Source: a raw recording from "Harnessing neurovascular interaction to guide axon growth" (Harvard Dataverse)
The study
The authors grow microvessels from human brain endothelial cells (hCMEC/D3, unlabelled) and GFP-labelled human brain pericytes in collagen/hyaluronan gels inside microfluidic devices, with or without interstitial flow, and test their barrier properties and relation to axons. No neurons or axons are described in this assay.

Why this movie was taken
It is one of several fields recorded for the barrier assay, in which 4-kDa FITC-dextran is perfused through the gel, outside the vessels. The file name indicates a high-hyaluronan gel grown without flow and names no thrombin (used in other recordings to disrupt the barrier). Day 5 per the paper. One confocal plane; grey is 488 nm fluorescence, with GFP (bright cells) and dextran (diffuse) sharing the channel; dye-excluding cells or lumens look dark. 39 frames, 92.7 s apart, 0 to 58.7 min, 0.82 µm/pixel. Perfusion onset and pump rate are unrecorded. Frames were smoothed and shrunk, with fixed contrast and gamma 0.7, and are not registered, so gel or focus drift can move cells or take them out of plane. The field was not selected for its content and need not contain a lumen; horizontal seams or abrupt view changes would be artefacts.

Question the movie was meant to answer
How does dextran fluorescence change over time outside and inside any vessel lumens when no thrombin is added?

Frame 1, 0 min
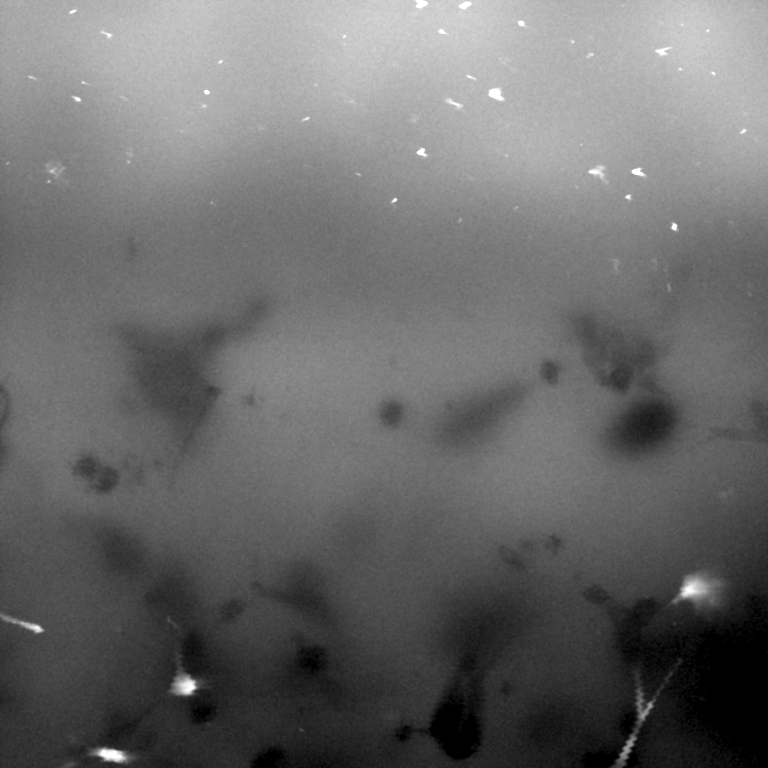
This gel rebuilds part of the brain's microvascular wall: hCMEC/D3 endothelial cells, meant to assemble into lumen-bearing tubes sealed by tight junctions, share a collagen/hyaluronan matrix with GFP-labelled pericytes, which in the brain wrap capillaries and support barrier function. Dextran of 4 kDa, small enough to move readily through gel pores, is supplied outside the vessels. A tight endothelium should therefore keep a lumen darker than the surrounding gel, whereas a leaky one would let it fill. With no thrombin named, this field should report the resting barrier.

Dextran has already entered most of the matrix but is not equilibrated: its signal is strongest in a speck-filled zone at the top, possibly supply fluid, and weakens through the gel to the lower edge, with the lower right corner almost black. That corner may be gel still poor in tracer or gel shaded by a large dye-excluding structure. Unlabelled cells, probably endothelial, exclude dextran and appear as rounded, clustered or elongated dark bodies, many blurred because they lie out of plane. A few pericytes shine in the lower gel, some extending thin processes; one process rises from below the field and forks in the dark corner. Only a thin-rimmed structure cut by the left edge hints at a wall around a space. Elsewhere exclusion may reflect solid cell bodies rather than a sealed vessel.

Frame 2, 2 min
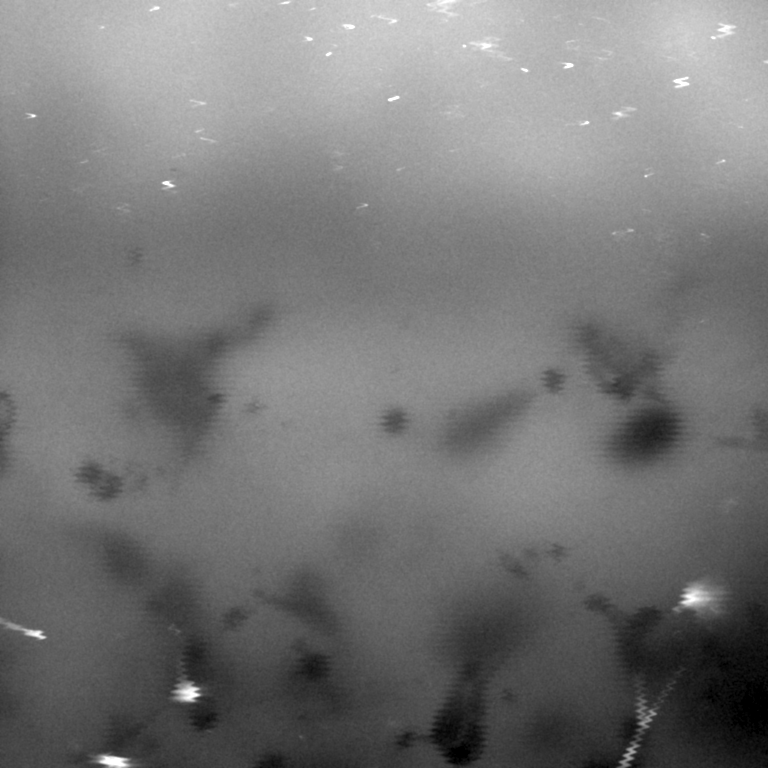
Dextran is still loading the matrix. In about 93 s the middle and lower left gel gain brightness by nearly equal steps, and the nearly black lower right corner lightens about half as much. A 4-kDa dextran can diffuse on the order of 100 µm in this time, so diffusion alone could account for the change, though perfusion may add to it. No advancing front is resolved in the corner: slowly loading gel, or gel partly shaded by an excluding structure in another plane, would both lighten this way.

The dark, probably endothelial bodies stay dark as their surroundings brighten, which makes the branched one beside the corner pericyte easier to pick out. They show no obvious filling, but without a resolved lumen this is cell exclusion, not proof of a tight barrier.

The bright specks near the top are rearranged while the cells below keep their relative positions, so that zone is probably the fluid-filled supply channel. Cells and pericytes shift together by about 7 µm away from it, which is gel or stage movement, not migration; the pericytes' jagged processes are scan jitter.

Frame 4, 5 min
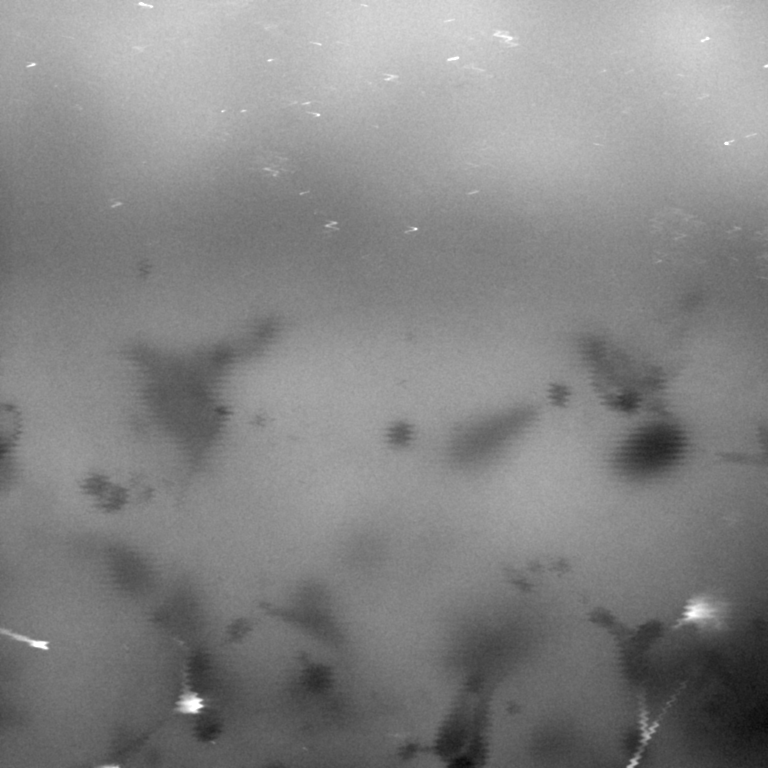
Dextran keeps loading the matrix. The middle and lower left gel brighten quickly, the lower left still dimmer, and the lower right corner brightens steadily but remains the darkest region, gaining just over half as much as the lower left gel. Simple diffusion from the channel would not by itself give such a difference at similar depth. The corner may be farther from the source, less permeable, or partly shaded by an out-of-plane excluding structure.

The middle gel is now also brighter than the band just below the supply channel, which at the start was the brighter of the two. Tracer may arrive from other planes, or that band may be optically dimmed. The channel itself has hardly brightened, so at this stage the gel is closing on its source.

The rounded body stays dark, and the branched one beside the corner pericyte stands out more sharply. Neither shows a resolved lumen. Cells and pericytes shift together by 10-15 µm away from the channel, somewhat farther in the upper gel than in the lower left, which points to gel or stage drift with some deformation rather than migration.

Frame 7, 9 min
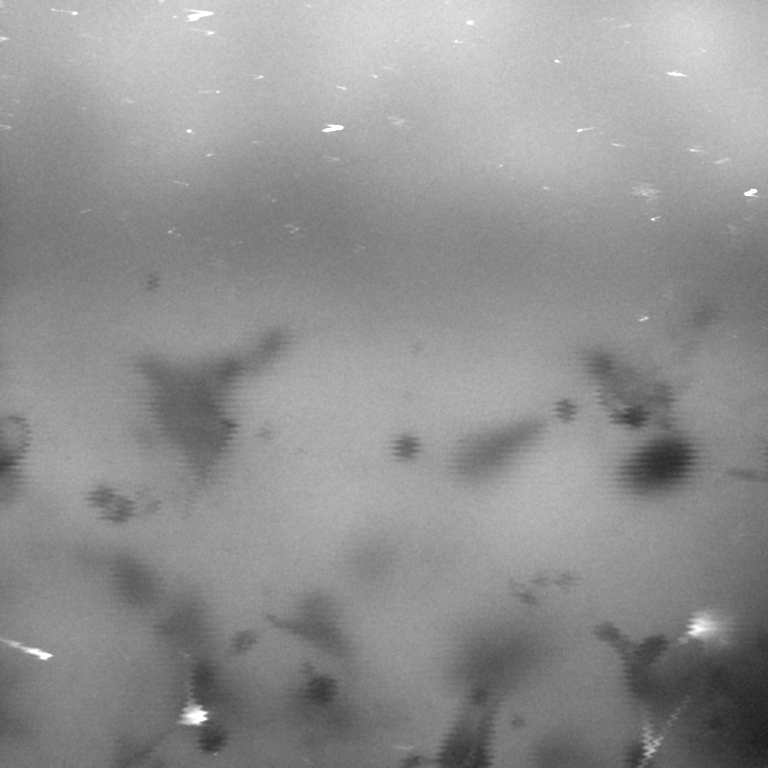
Dextran is still loading the gel, but more slowly: the middle gel's rise falls to roughly half its 2-5 min rate. The lower left is close to the middle gel, while the lower right corner stays darkest yet keeps brightening, by about 60% as much as the lower left gel. The rounded body and the branched body beside the corner pericyte remain clearly darker than their surroundings, so these structures, probably endothelial, still exclude tracer.

One structure at the left edge, carried further into view, shows a thin dark rim around an interior nearly as bright as the gel. It could be endothelial wall around a small lumen that dextran has entered, or just a cell curved around gel. Its interior already had much the same brightness relative to the gel at 5 min, so no filling was captured and it says nothing firm about the barrier.

Bright specks also come and go in the dim band, so at least part of that band is probably channel fluid. Cells in the upper right move farther than those on the left, about 15 against 10-12 µm, indicating slight rotation or deformation of the gel rather than pure stage shift; no pericyte visibly migrates.

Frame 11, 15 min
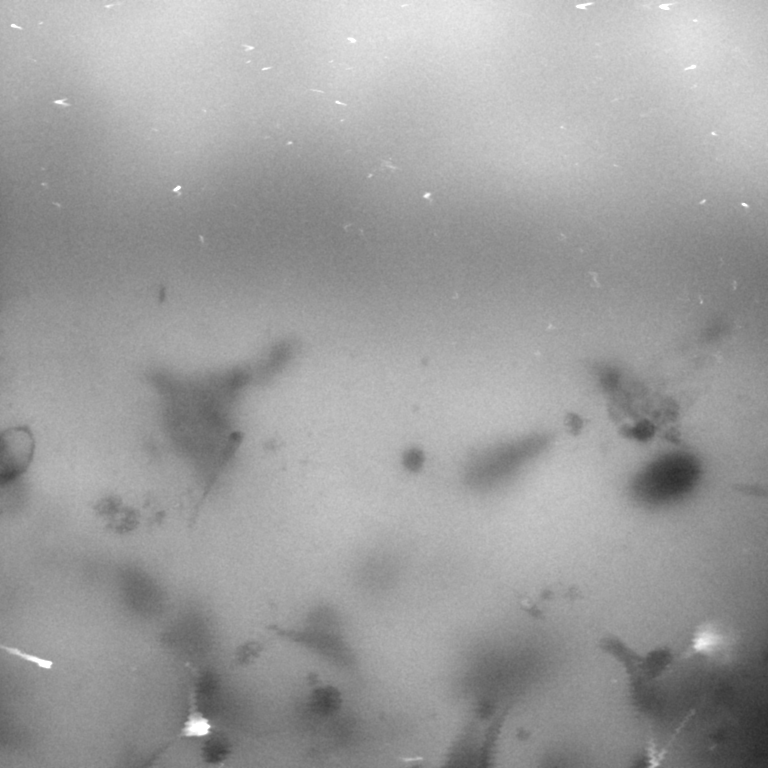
Dextran loading keeps slowing but has not levelled off: over these six minutes the middle gel gains about 12%, the lower left gel 17%, and the lower right corner still rises with them from its lower base. The supply channel brightens by about 7% as well, so the gel is partly following a rising source and not only running down a shrinking gradient, although lamp or detector drift could contribute. The rounded body and the branched one beside the corner pericyte stay much darker than the gel, so no entry of tracer is evident.

The ring at the left edge is now the best lumen candidate. Its thin dark rim looks nearly continuous, with a darker mass on its lower side, and its interior still nearly matches the gel. It could be an endothelial wall around a tracer-filled space, a vacuolated cell, or a dead cell permeable to dextran; light from neighbouring planes could also brighten it.

Scan jitter has eased, and a thin process beside the large triangular body is easier to see. The left cluster now looks like pale grapes, whereas in the steady first image it was two solid dark lobes, and a small cell above the branched body shows a pale centre. Either focus has shifted or these cells are blebbing or dying. Gel drift continues, without clear pericyte migration.

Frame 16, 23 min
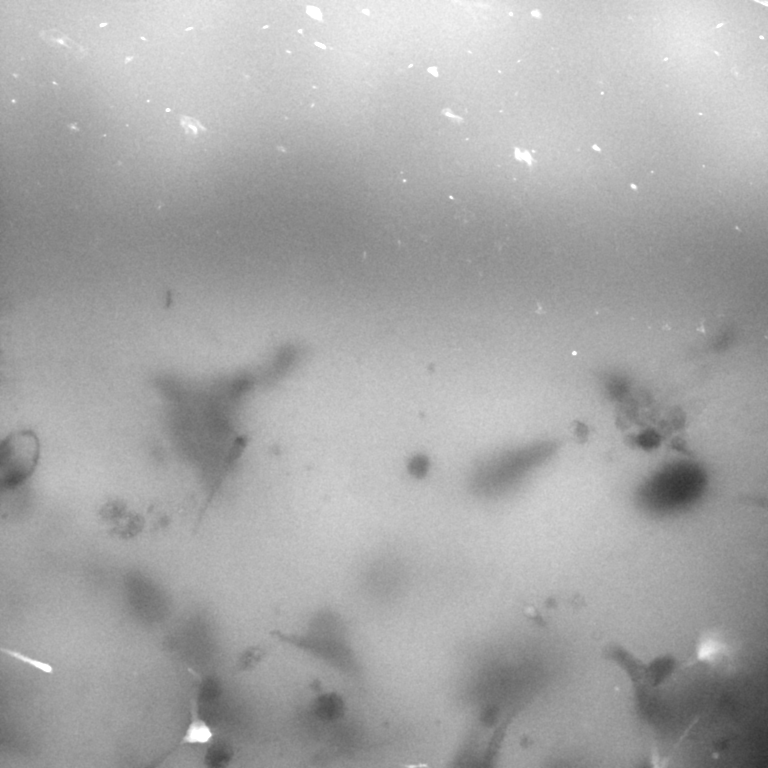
Dextran loading has slowed further but continues: over eight minutes the middle gel brightens by about 10%, the lower left by 12%, and the darker lower right corner by about a fifth of its own level. The supply channel rises too, and the gap between it and the middle gel barely changes, so the gel now seems to follow its source as much as catch up with it; instrument drift is not excluded. The corner therefore slows in step with the rest of the gel while staying dimmest, and its border is fairly crisp where it meets the branched body and nearby pericyte. Gel shaded by a large excluding structure, partly out of plane, looks more likely than slow gel alone. That structure could be a cell mass or a lumen; no continuous endothelial wall settles which.

The rounded and branched bodies remain dark after prolonged exposure, consistent with exclusion. The ring's interior still nearly matches the gel above its dark lower mass, with no filling step.

Steadier scanning resolves the lower left pericyte's compact body and upward process, and pale-centred lobes in the right-hand cluster, possibly blebs. Neither is clearly new growth. Cells again shift together, so this is drift; larger bright clumps in the channel are probably carried debris or aggregates.

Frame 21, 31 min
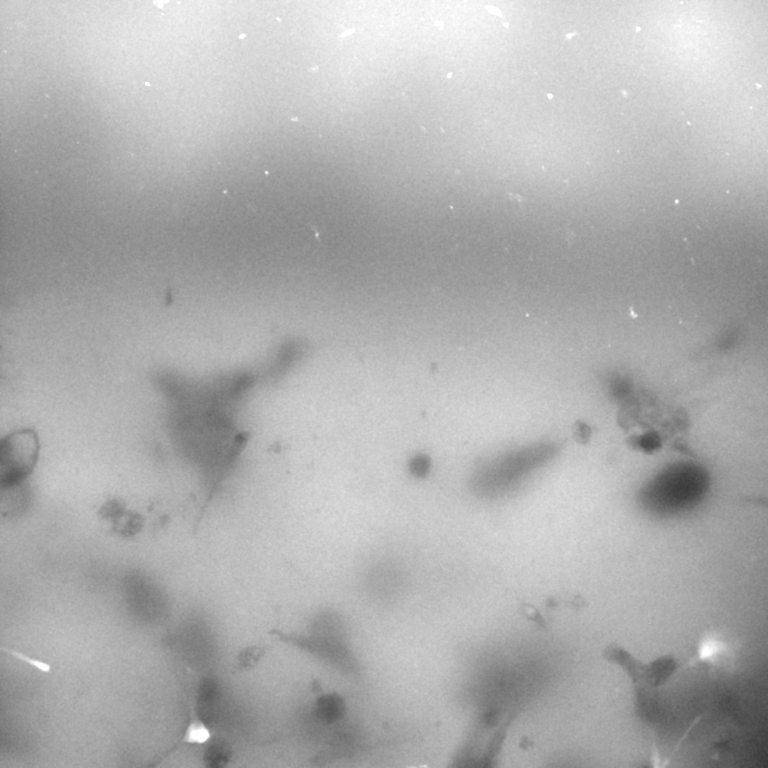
Dextran still rises slowly: the middle and lower left gel gain about 8-9% in eight minutes, and the lower right corner about 12% from its lower base. The supply channel brightens alongside them, so a slowly rising source probably helps carry the gel upward, although instrument drift is possible. Because the corner keeps pace yet stays dark behind its border with the branched body, a mostly out-of-plane excluding structure fits better than gel that fills late, though this does not separate a solid cell mass from a lumen.

The rounded and branched bodies still exclude tracer. The ring's rim looks sharper and more angular, but its interior still nearly matches the gel, with no filling step. A rounded outline inside the large triangular body and a small pale-centred, tailed cell above the branched body are clearer, probably through slight focus drift rather than reshaping.

Moving specks reach the lower edge of the dim band and overlap the first gel, whereas a small dark body there stays put. Fluid and gel probably overlap in depth along a sloping interface. The gel has almost stopped moving: cells and pericytes shift by only a micrometre or two. The lower left pericyte begins to dim, most plainly in its upward process.

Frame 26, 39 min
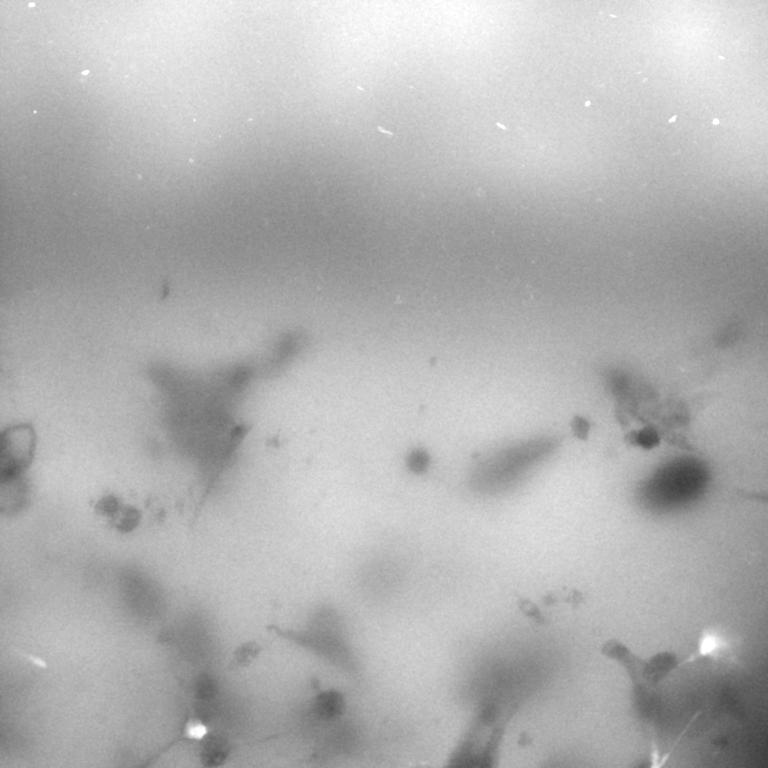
Dextran approaches a plateau: the middle and lower left gel gain only about 4% in eight minutes, and the supply channel about 2%. The lower right corner stays darkest and the rounded body remains dark, which still fits exclusion but resolves no lumen.

Most other change now comes from slow focus drift, tilted across the field. On the left, the far-left pericyte process fades and appears shorter over several frames, and the lower left pericyte loses about a quarter of its GFP signal. Beside the dark corner, the pericyte body becomes brighter and sharper, and the forked process rising from below also brightens. Opposite changes in neighbouring pericytes argue against general bleaching and probably mean that the left cells are leaving the plane as the corner ones enter it, though retraction or local GFP loss is possible.

Meanwhile the left cluster returns to the darker, solid lobes it had at 0 min, and the small tailed cell loses its pale centre. Pale centres therefore depend largely on focus and are weak evidence for blebs. The same caution applies to the ring: its rim looks boxier and its interior still resembles the gel, but this is neither clear remodelling nor filling. The gel has also reversed, carrying cells up to about 5 µm back toward the channel.

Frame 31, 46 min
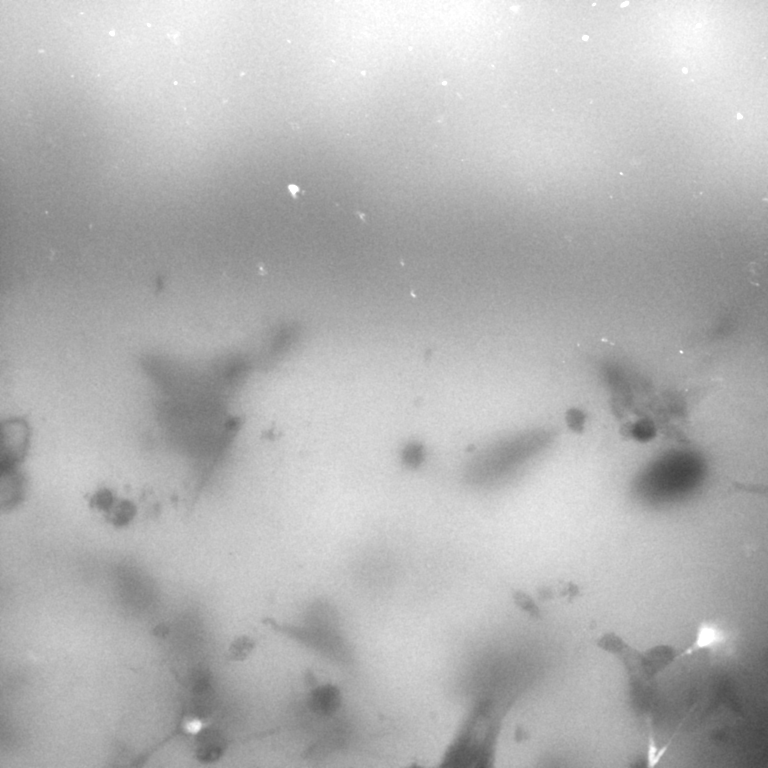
Dextran makes its last small rise, about 4% in the middle and lower left gel over these seven minutes, and the lower right corner remains darkest behind the same border. The rounded and branched bodies still exclude tracer, which is not a test of tight junctions. The ring's upper rim softens while its interior still nearly matches the gel, so no filling step appears; below its dark mass, a second rounded outline is emerging.

The far-left pericyte process dims steadily and is almost gone by 45 min. It fades in place instead of shortening toward a cell body, while the triangular body's thin tail also blurs. The lower left pericyte loses another quarter of its GFP signal as thin dextran-excluding processes around it become clearer. In the dark corner, by contrast, the pericyte body sharpens and a short process with a bright bead appears, pointing at the branched body; a faint extension lay there at 0 min, so this is probably focus and not growth. Of the two fork arms, both present from the start, the short one brightens and the long thin one weakens. Loss from the focal plane therefore remains likelier than retraction, though local GFP loss is not excluded.

Cells continue together back toward the channel, opposite to the early drift, with no clear pericyte migration.

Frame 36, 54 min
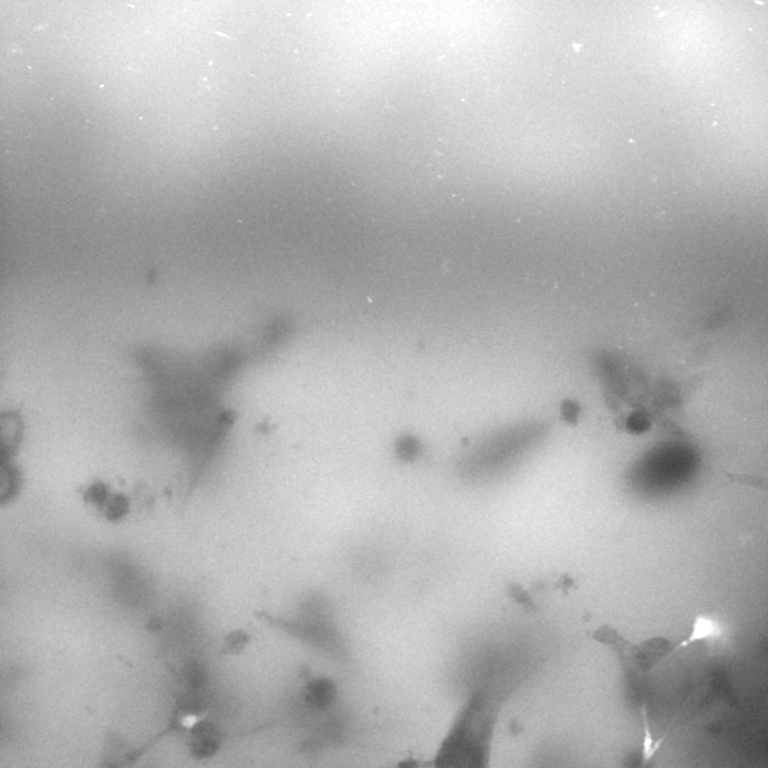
Dextran has reached a plateau: the middle and lower left gel dip by about 1%, as does the supply channel, so no further net loading is seen. The rounded body still excludes tracer.

At the left edge, the body below the ring's dark mass now shows its own rim around a paler interior. One lumen beside a solid mass is too simple a picture: these may be two vacuolated or blebbed cells, or a folded endothelial wall. Focus drift probably exposed the second compartment, so this is not evidence of filling, and lobes of the branched body likewise become paler and outlined without proving dextran entry.

In the lower right corner, an irregular cell stands out darker than its surroundings. The corner therefore contains tracer-bearing gel in or near this plane and is unlikely to be one solid cell mass here, though shading from another plane remains possible.

The lower left pericyte's body dims again and the long fork arm nearly vanishes, while the corner pericyte's body and its beaded process toward the branched body grow sharper and brighter. Such opposite changes again favour a focus shift over general bleaching. Cells keep drifting together toward the channel, by 7-10 µm, without clear migration.

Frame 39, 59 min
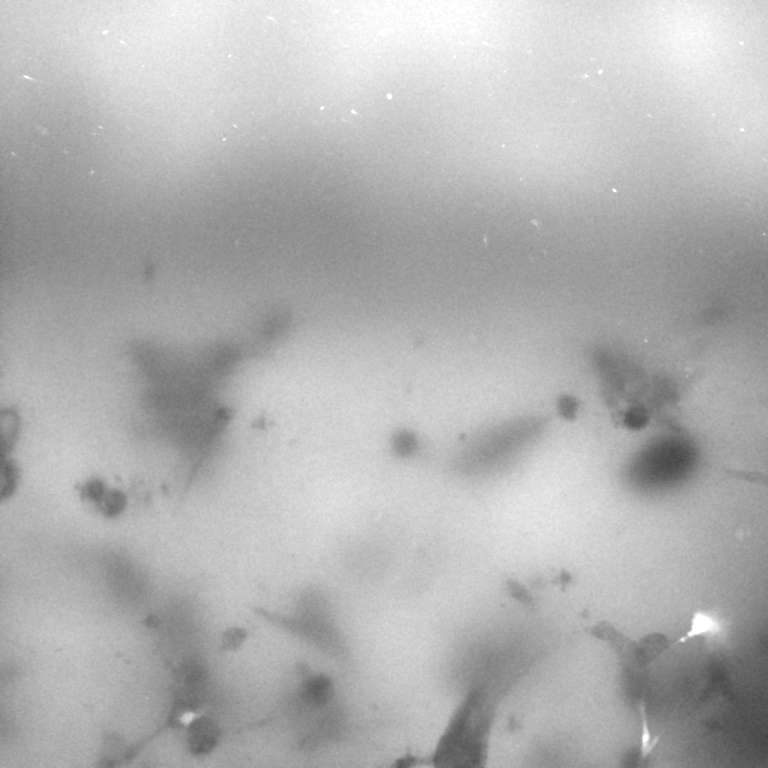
Dextran ends the hour at its plateau: the middle and lower left gel change by no more than about 1%, so little net tracer movement remains, although the lower right corner is still darkest. The rounded body stays dark without gradual filling. It measures roughly 65 by 48 µm, two to three times the width of the isolated round cell at its level in the gel, though blur inflates its size. It may not be a single cell with intact membranes; it could also be a cell cluster or a closed, tracer-excluding lumen lying out of plane.

Cells and pericytes shift together by up to about 5 µm, toward the channel and the left edge, carrying the two-compartment ring partly out of view. The long arm of the forked process is almost lost while the corner pericyte's body stays bright, again probably focus loss.

Overall, this field shows tracer loading the matrix without a visible filling event. With no resolved lumen, it cannot establish how tight the endothelial barrier is.

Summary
Hyaluronan-rich collagen lets 4-kDa dextran move through its pores, while intact cells or sealed vessels should exclude it. Dextran loaded the gel with a time constant of about 15-17 min: roughly half of the hour's rise came by 9 min, four-fifths by 23 min and nine-tenths by 31 min, with a plateau only from 46 to 59 min. The supply channel also brightened by about a third, mostly between 9 and 39 min, and its gap to the middle gel hardly narrowed after 15 min. Much of the later rise may therefore be gel following its source, although instrument drift could contribute. The lower right corner lagged only slightly, in the first minutes, and then completed the same fraction of its rise as the lower left gel. Its lasting darkness fits gel partly shaded by an out-of-plane excluding structure better than slow filling.

Unlabelled, probably endothelial bodies stayed darker than the gel. They lightened somewhat, which out-of-plane dextran could explain without entry. Pericytes showed no clear migration. The gel carried cells some 45-60 µm away from the channel by 23 min and partly back after 31 min, by different amounts across the field, while focus changes altered which processes and lobes were visible. Other fields of the set show a similar reversal, so it is not behaviour of these cells.

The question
Partly. Outside any lumen, dextran fluorescence rose quickly (0 to 9 min), then ever more slowly (to 46 min), and was level from 46 to 59 min. Inside lumens, the movie gives no answer. The only candidate, the ring at the left edge, held an interior at about 80-86% of the nearby gel whenever it could be measured, from 0 min on. It showed two compartments by 46-54 min and was partly out of view at 59 min. No filling was captured, and a vacuolated cell would look similar. The rounded dark body stayed darker than the gel but has no resolved wall. Neither a tight nor a leaky barrier can be concluded, and the absence of thrombin cannot be assessed without a matched thrombin field.

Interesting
1. The corner pericyte sends a short, beaded process to the branched, dextran-excluding body (46 to 59 min). A faint extension is already there at 0 min, so it came into focus and probably did not grow. This could be pericyte-endothelial contact. Proximity is fairly clear; contact and cell identity are uncertain. CD31 staining with three-dimensional imaging would test both.

2. The lower left pericyte loses about two-thirds of its GFP signal between 23 and 59 min, while the corner pericyte becomes brighter and dextran-excluding processes beside the fading cell come into view. Opposite changes in two pericytes favour tilted focus loss, but local GFP loss or damage remains possible; confidence is moderate. Repeated z-stacks with a viability dye would separate them.

3. The ring and lobed clusters may be vacuolated or blebbing cells, or early lumens: in umbilical-vein endothelial cells in collagen, vacuoles fuse to form the luminal membrane (PMC5598984). The left cluster is solid at 0 min, pale-lobed at 15-31 min and solid again by 46 min, so its look depends on focus and confidence is low. Membrane and junction labelling (such as VE-cadherin), an apoptosis marker and z-stacks taken before dextran arrives could distinguish these.

